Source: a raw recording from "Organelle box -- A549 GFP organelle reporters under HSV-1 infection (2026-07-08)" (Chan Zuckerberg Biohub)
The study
Live A549 human lung adenocarcinoma cells, each well carrying one GFP-tagged organelle marker, were left uninfected or infected with mCherry-tagged herpes simplex virus 1 (HSV-1) at MOI 3 and imaged on a spinning-disk confocal every 3 h.

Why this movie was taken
It is one field of an uninfected control well (D4), from a collection made to compare organelles with and without infection; 18 control and 32 infected fields were filmed with this marker. Top left: GFP-PEX3, marking peroxisomes (maximum projection, which may not span the cells' whole depth). Top right: label-free phase, reconstructed from brightfield, one plane. Bottom left: the viral mCherry channel, one plane; no virus was added to this well. Bottom right: Hoechst (DNA), one plane. Seven frames, at 0, 3, 6, 9, 12, 15 and 18 h after virus was added to the infected wells; 0.351 µm per pixel. Fluorescence is shown at fixed contrast with gamma 0.7, and the brightest parts can saturate. Bleaching, drift and focus are not corrected. Cells can move, divide or detach unseen between frames. The field was not chosen for what it shows.

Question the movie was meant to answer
Without virus, do the number, brightness and arrangement of peroxisomes, the cells and their nuclei change over 18 h, and if so how?

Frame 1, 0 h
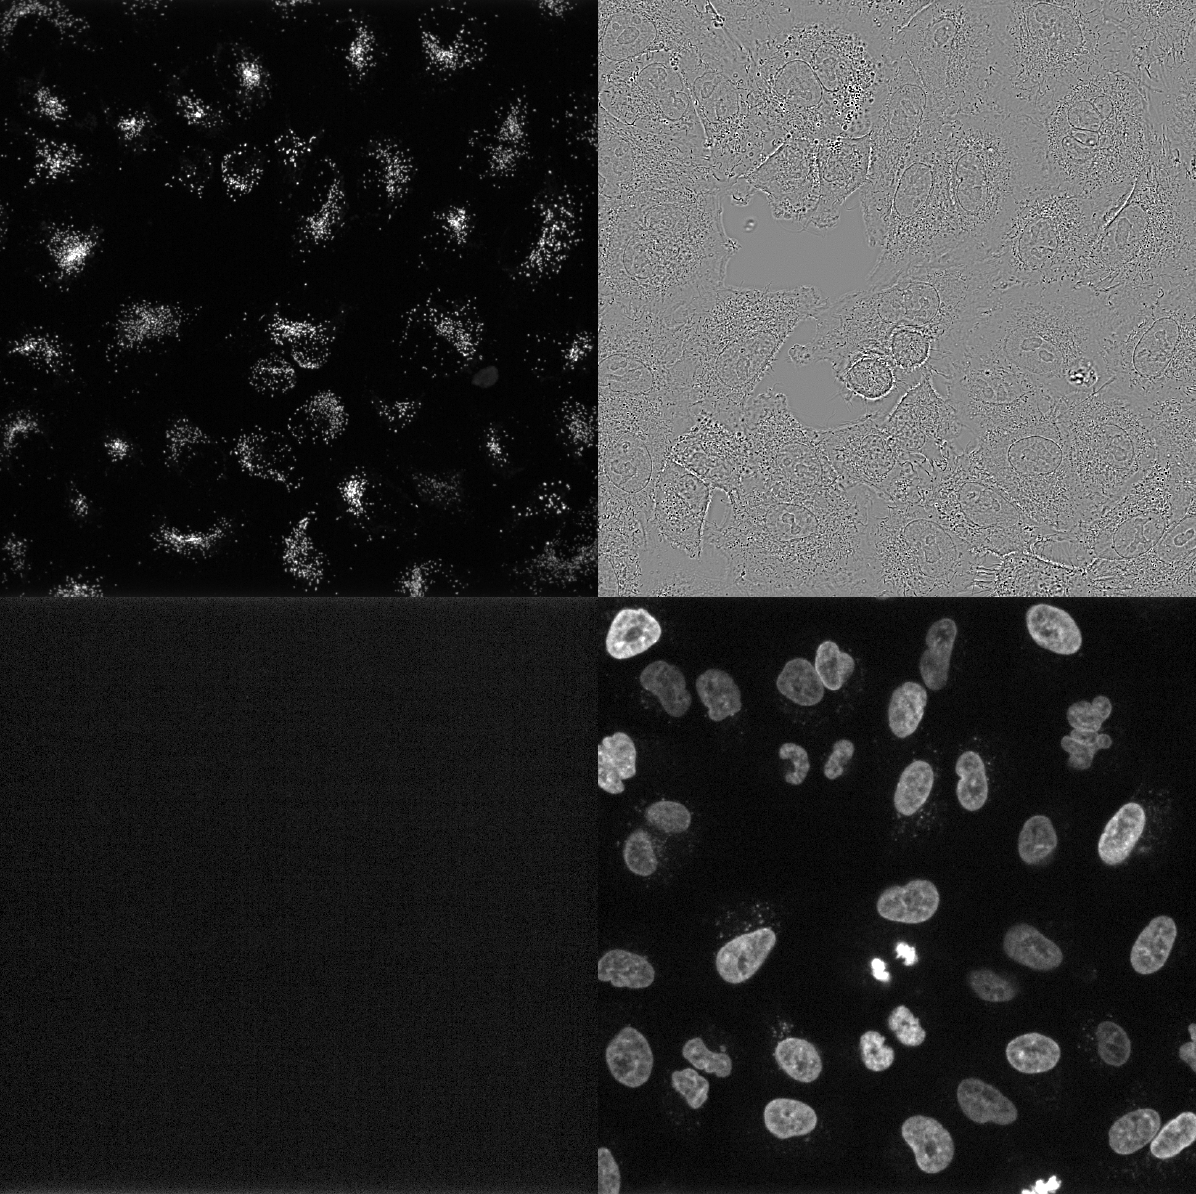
These A549 cells form a nearly confluent epithelial layer, with a few cell-free gaps that their edges could still spread into. Each GFP-PEX3 dot marks a peroxisome, or a small cluster of them. PEX3 sits in the peroxisomal membrane and helps insert other membrane proteins; from other work, peroxisomes oxidise very-long-chain fatty acids, break down peroxide, multiply by growth and fission, and move along microtubules. This uninfected well tests how much peroxisomes and nuclei change through growth and division alone, the baseline for judging HSV-1.

At 0 h the culture is healthy and cycling. Most cells gather their peroxisomes beside the nucleus, some in a tight cluster and others in a looser crescent or scatter, probably around the microtubule-organising centre. Marker brightness differs between cells, which could reflect expression or organelle density. Near the centre, a cell is finishing mitosis: two compact, bright chromatin masses lie in two touching round daughters, and both contain peroxisomes, so the organelles are being shared out. Condensed chromatin at the lower edge suggests another mitosis, and nearby pairs of small nuclei are probably recent daughters. A few nuclei are lobed, probably reflecting the genomic instability of this tumour line. The mCherry channel shows only background, as expected without virus.

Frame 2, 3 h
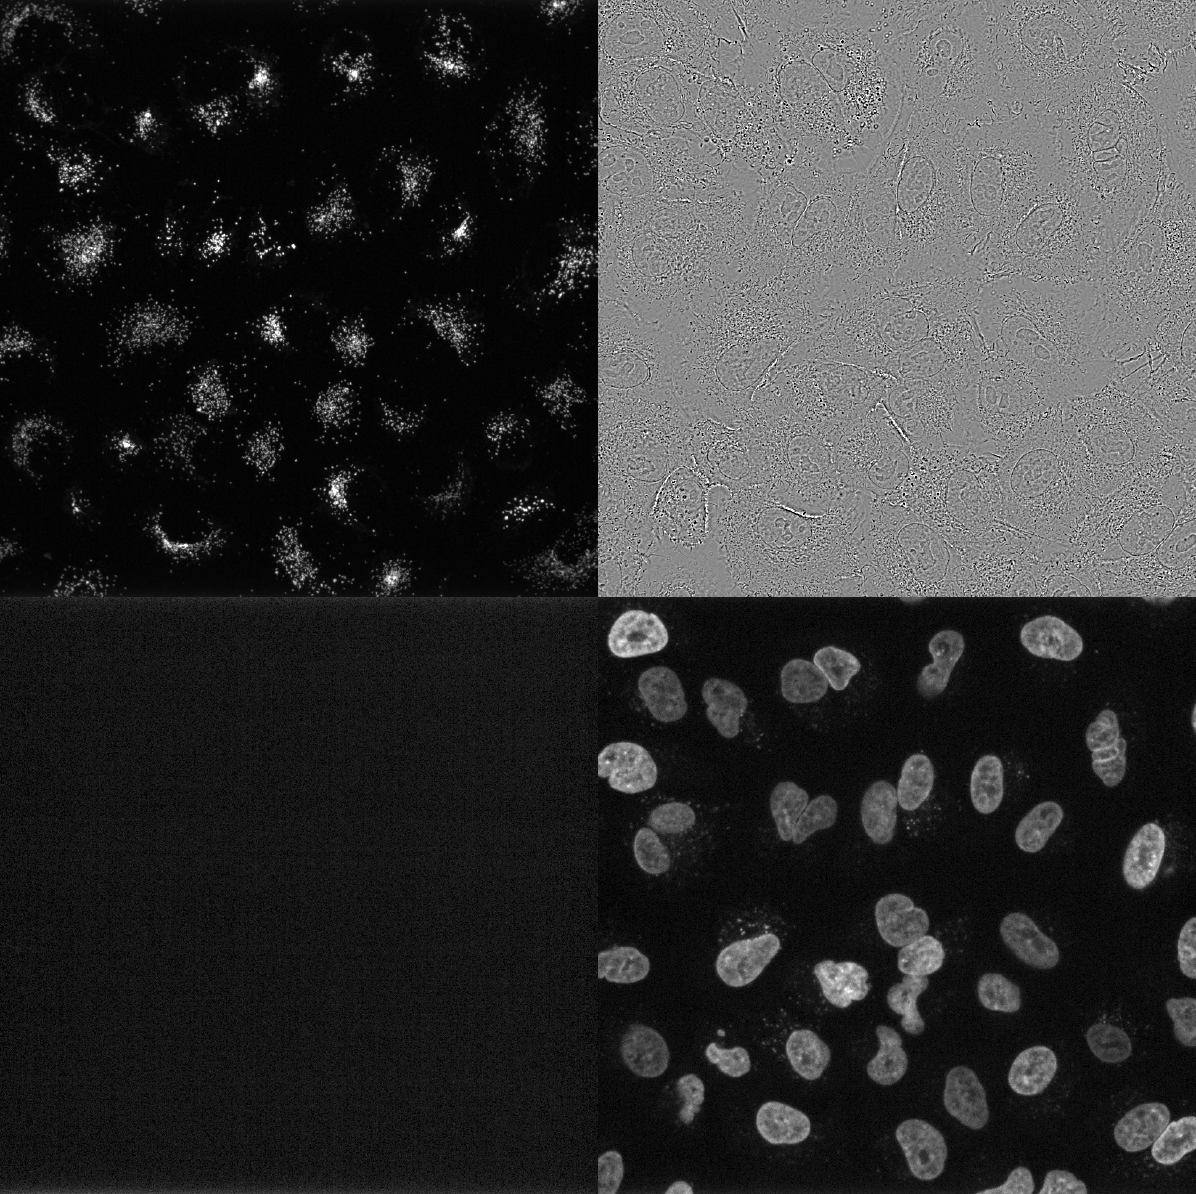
The layer closes its gaps while the divisions seen at 0 h finish. Cells bordering the two central spaces have spread and crawled across them, leaving almost no open surface there. The pair with small curved nuclei moved into the upper space, and their nuclei have become larger and flatter, as expected for young daughters re-entering interphase. A neighbour with sparse, bright peroxisomes probably travelled nearly 40 µm the same way, with its organelles following its nucleus.

The central mitotic pair has flattened, and its chromatin has decondensed into two larger nuclei, one strongly lobed. Each probably has its own peroxisome cluster at one side, consistent with inheritance followed by regrouping near the microtubule-organising centre. Two interphase nuclei now lie where chromatin was condensed at the lower edge, supporting a completed division there.

Elsewhere, clusters tighten or loosen without a shared trend or obvious brightness change, so peroxisome arrangement varies as healthy cells move and spread. mCherry remains at background.

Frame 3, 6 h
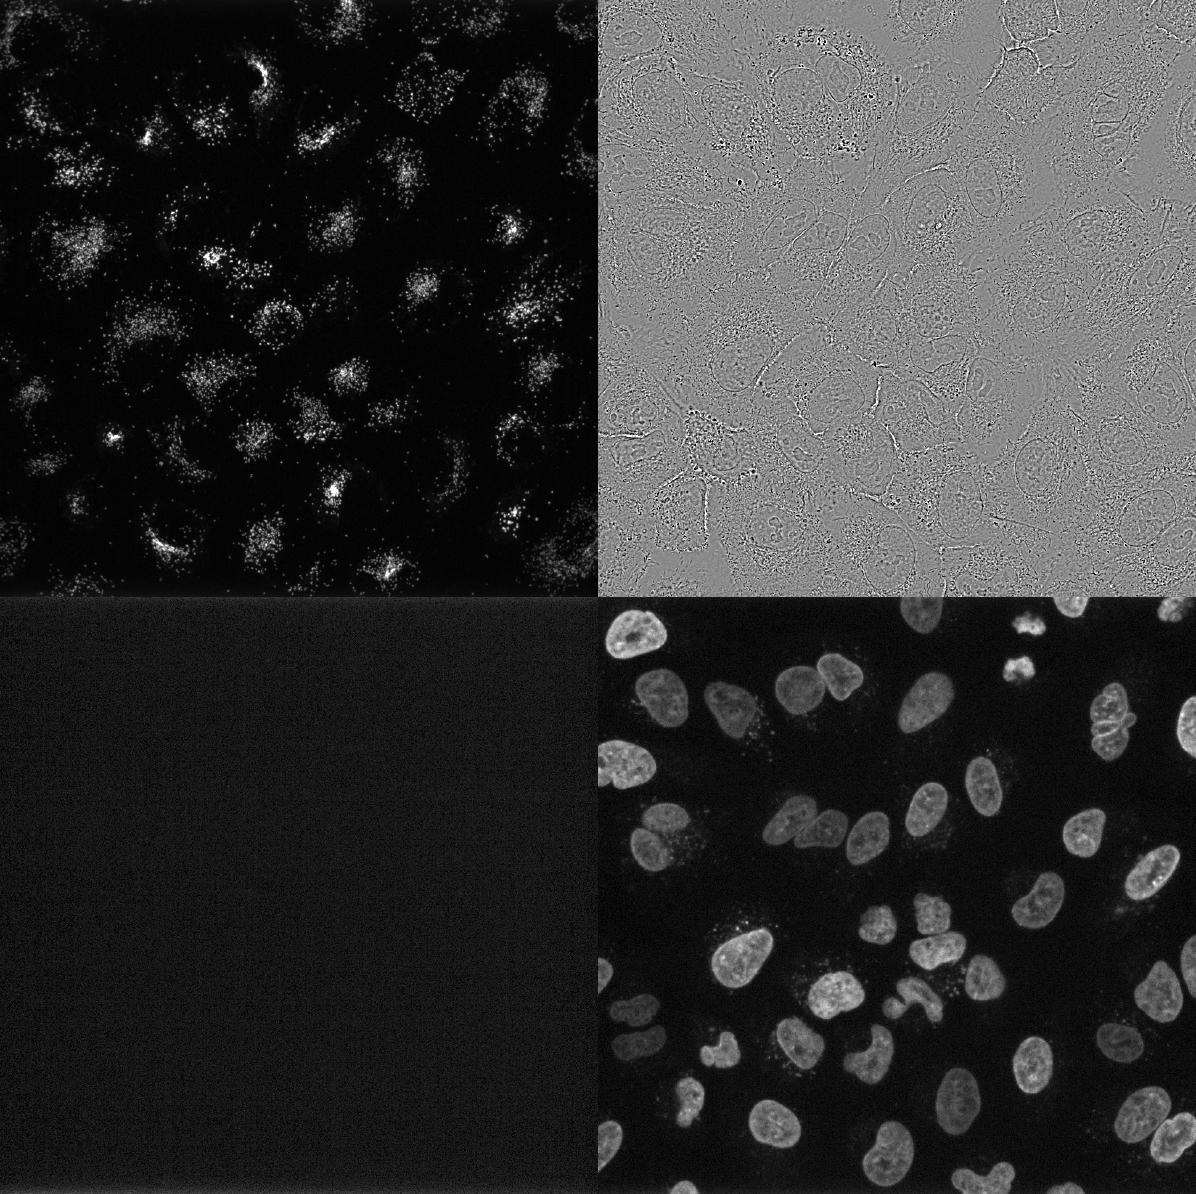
The culture keeps cycling, and peroxisomes spread out as cells divide. Near the upper right edge, the cell with one large nucleus at 3 h has entered late mitosis: two compact chromatin masses lie in adjacent daughters, and its dense peroxisome patch has become discrete dots. Roughly three quarters of the visible marker lies in one daughter, although the other reaches the field edge and may be partly hidden. Dispersal fits microtubules rebuilt into a spindle no longer gathering the organelles beside the nucleus, but it need not give equal shares.

Two other divisions have probably finished. In the centre, two small, coarse-textured nuclei replace one large one; its tight peroxisome cluster is gone, leaving a loose ring around one daughter and sparse dots around the other, again an uneven split. Near the left edge, two small, dim nuclei now each have their own peroxisome patch. Such daughters may regroup their organelles later.

Interphase cells also remodel: one bright cluster near the top stretches into an arc along its nucleus, and the bent nucleus beside it becomes oval as that cell moves. Total peroxisome number cannot be judged by eye. mCherry stays at background, so this dispersal needs no virus.

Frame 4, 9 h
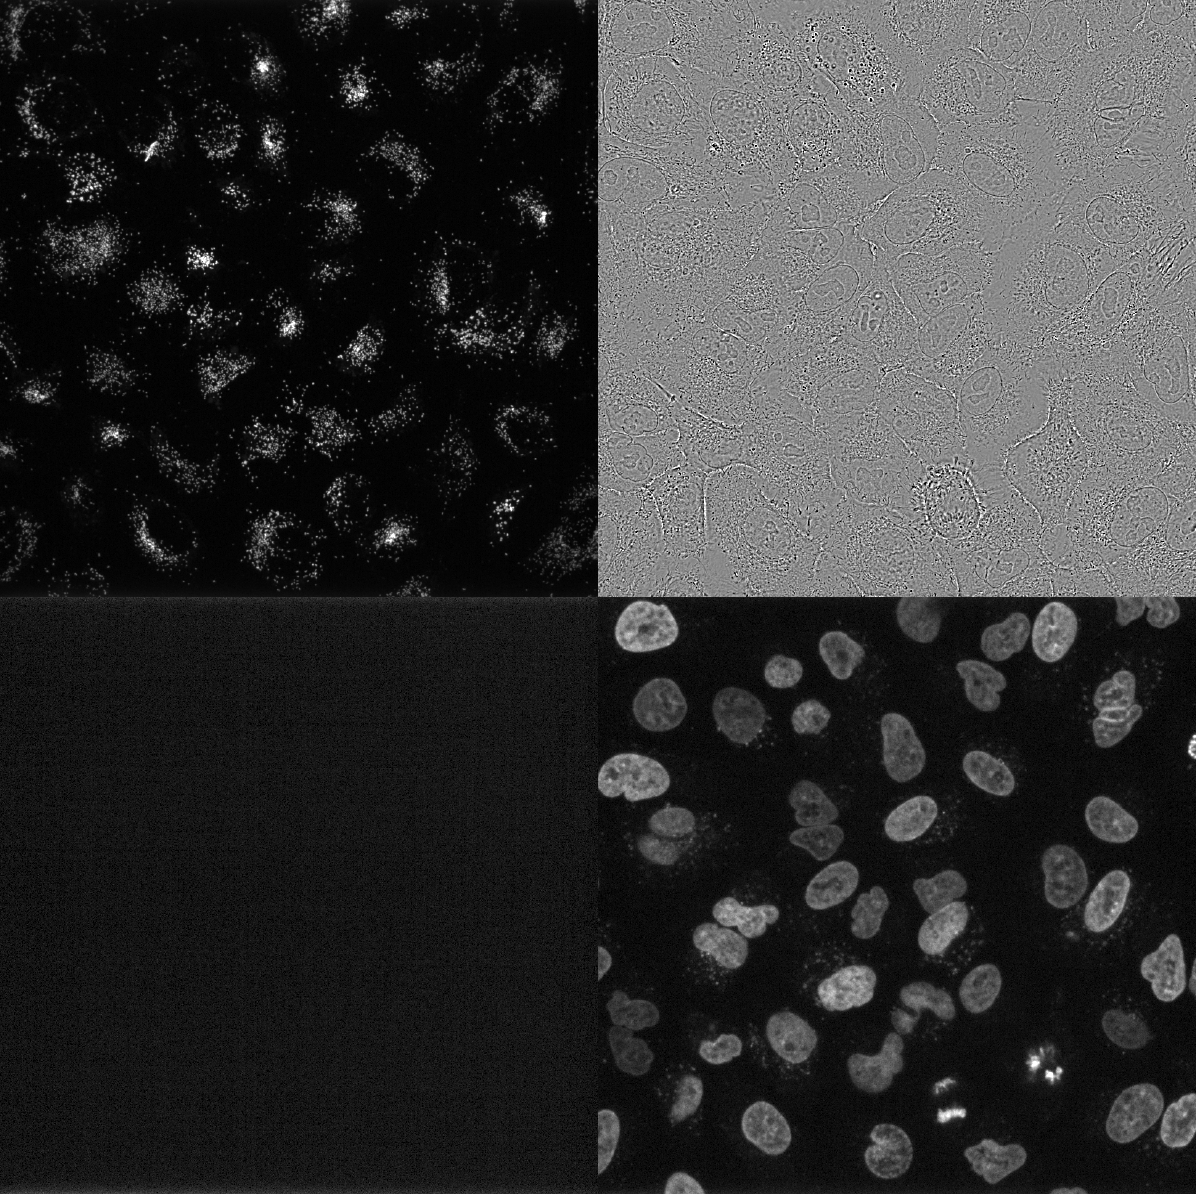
Division continues, and the peroxisomes now show both halves of their cell-cycle rearrangement. At the lower centre, a rounded cell is in anaphase, its chromatin in two compact masses about 11 µm apart; its tight 6 h peroxisome cluster has opened into a lopsided arc of dots, consistent with the spindle replacing the interphase microtubule array. About 70% of the visible marker lies in the half around one mass, so the sisters may inherit unequal shares. Farther right, a second cell holds several condensed chromatin clumps with dim, dispersed peroxisomes, probably prometaphase or a multipolar mitosis; apoptosis is less likely without blebbing. Chromatin has also condensed in a cell at the right edge.

Regrouping is clearest in the central daughter ringed by peroxisomes at 6 h, which now has a compact juxtanuclear cluster, supporting the earlier prediction; its sister still has sparse dots. The upper right pair has decondensed its chromatin and probably begun regrouping too. Two further divisions have probably completed, at the upper left and left of centre, where one peroxisome patch became two. mCherry stays at background.

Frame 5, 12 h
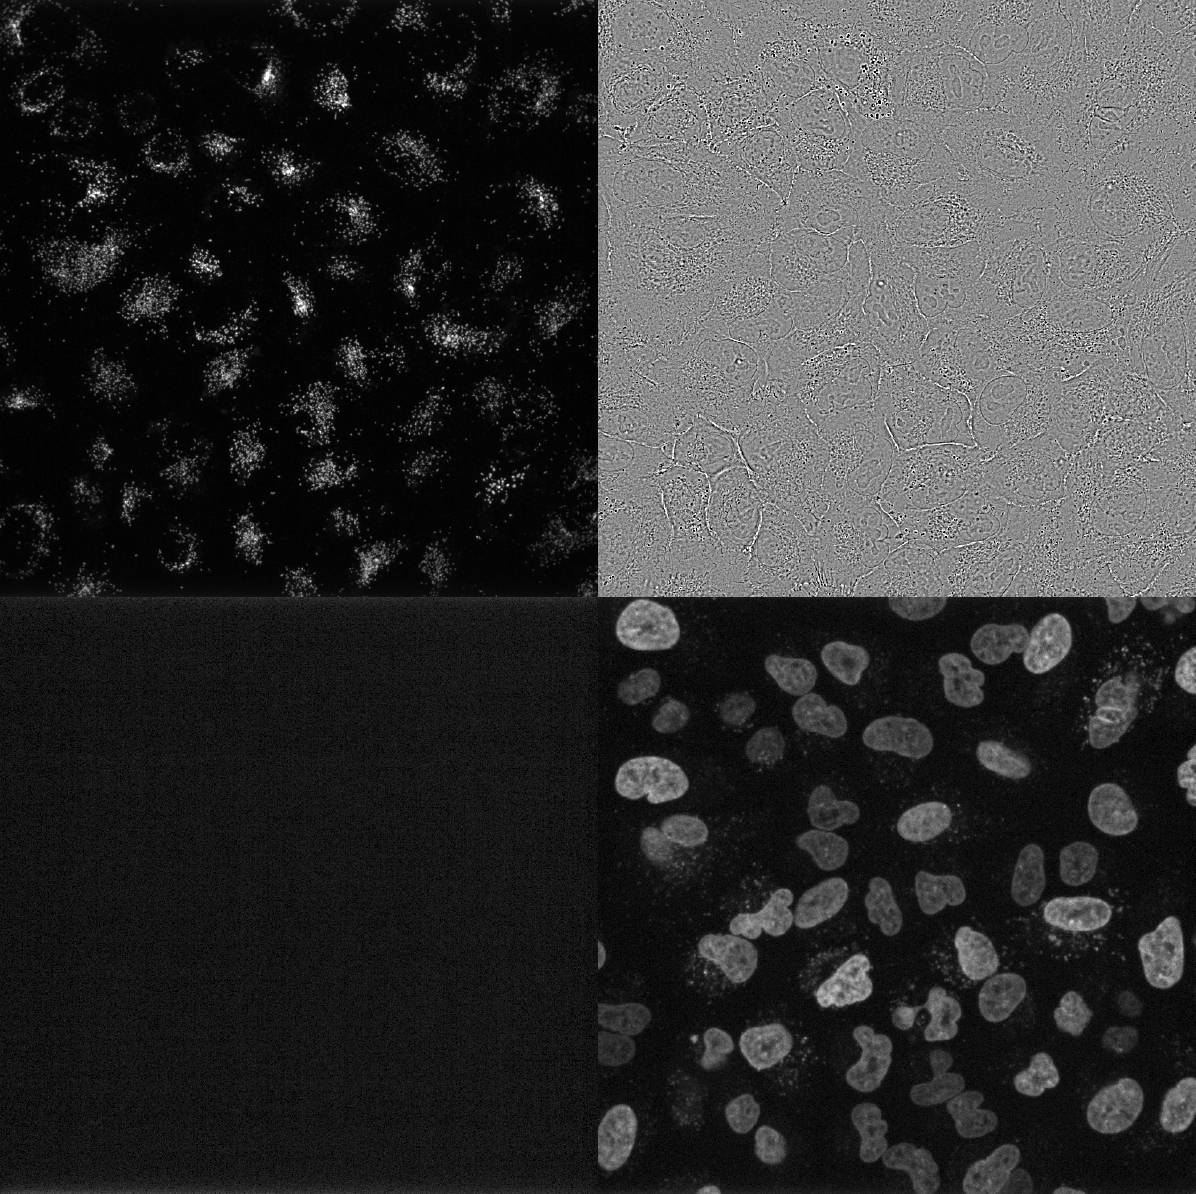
The culture goes through a burst of division, and the mitoses caught at 9 h have finished. The cell with scattered chromatin clumps has probably given rise to two small, lobed nuclei nearby, arguing against apoptosis and for division into two, perhaps with segregation errors. The anaphase pair has decondensed, and its arc of peroxisomes has become two patches, so regrouping can occur within about 3 h. One patch holds nearly four times the marker of the other, matching the lopsided arc seen in anaphase. Two nuclei also replace the condensed chromatin at the right edge.

About six more cells probably divided unseen, leaving pairs of small nuclei. At the upper left, a sharp peroxisome streak has given way to faint rings around two daughters. In a pair right of centre, one daughter has a bright cluster and the other only a faint patch. Their summed marker differs about 2.6-fold, so unequal inheritance is likely and tight packing alone does not explain the contrast.

A small nuclear body tethered to a lobed nucleus at lower centre fits genomic instability. mCherry stays at background.

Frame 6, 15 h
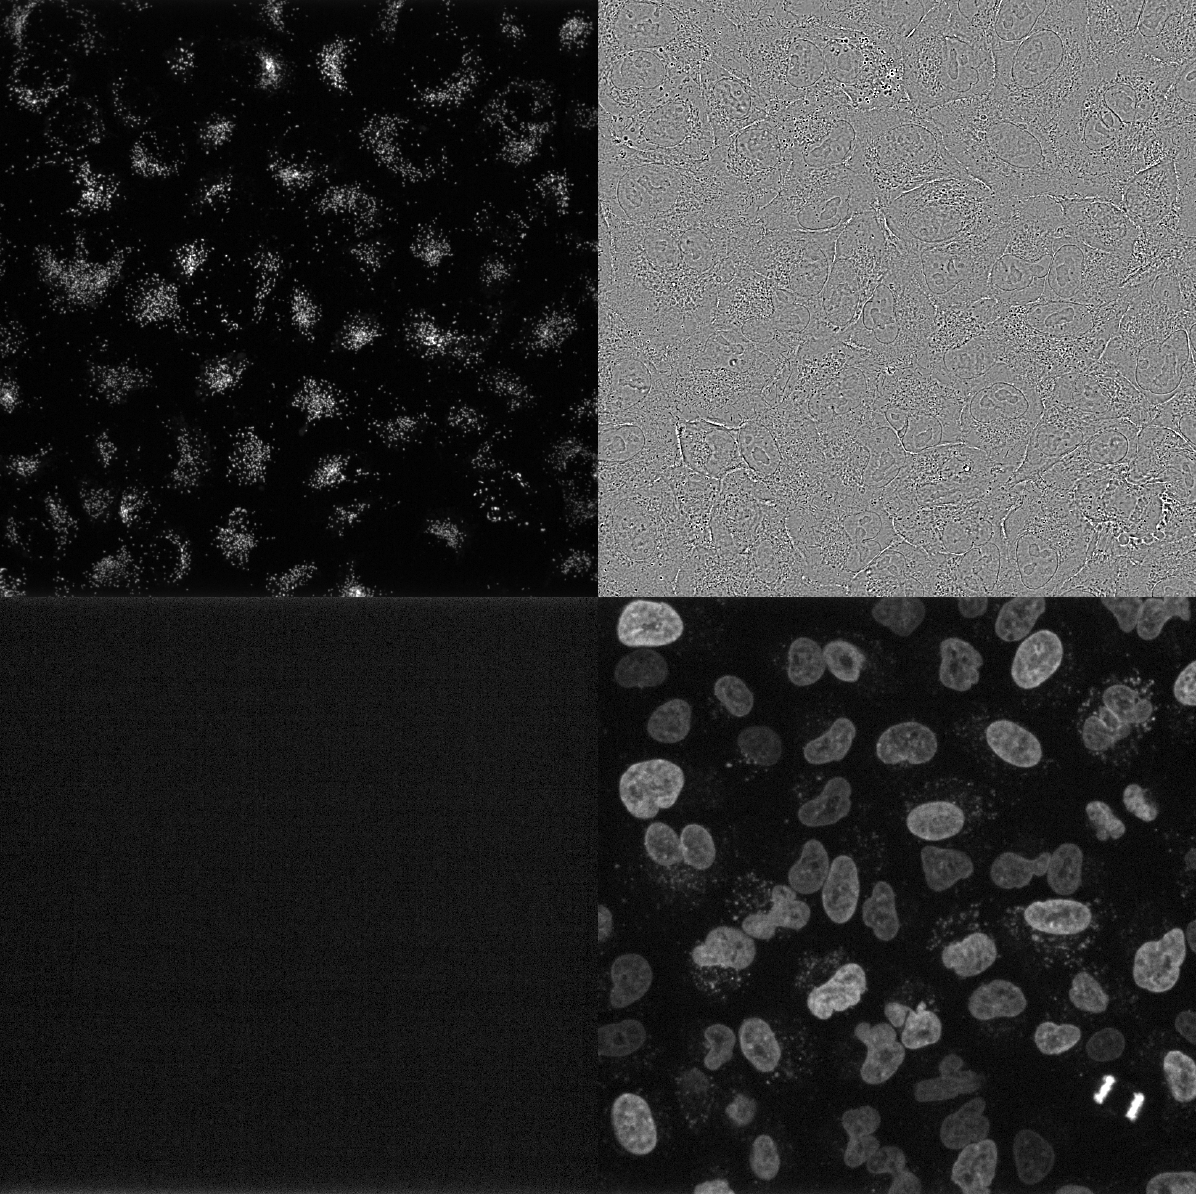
The culture returns to steadier cycling, and most new daughters grow and regroup their organelles. A cell at the lower right, in interphase at 12 h, is now in anaphase: two parallel chromatin plates stand roughly 12 µm apart. Its bright peroxisome group has opened into discrete dots, but almost 80% of the visible marker lies in the half around one plate. This differs from HEK293 and HeLa cells, where peroxisomes cluster at both spindle poles, a pattern proposed to give daughters equal numbers (PMC2633614), although organelles outside the imaged depth could be missed. To the upper right, two small, coarse nuclei have probably replaced one large one, and its tight peroxisome cluster has loosened into a smaller patch and scattered dots.

In the unequal pair right of centre, the fainter daughter has a clearer patch, but its sister still carries about 2.4 times as much marker, so the difference persists after regrouping. The two lobed nuclei attributed to the cell with scattered clumps are smoother, suggesting recovery, though segregation errors remain possible. Small bodies still adjoin the abnormal lower-central nucleus.

Interphase clusters near the top stretch into arcs without dimming consistently, so rearrangement is not confined to division. mCherry stays at background.

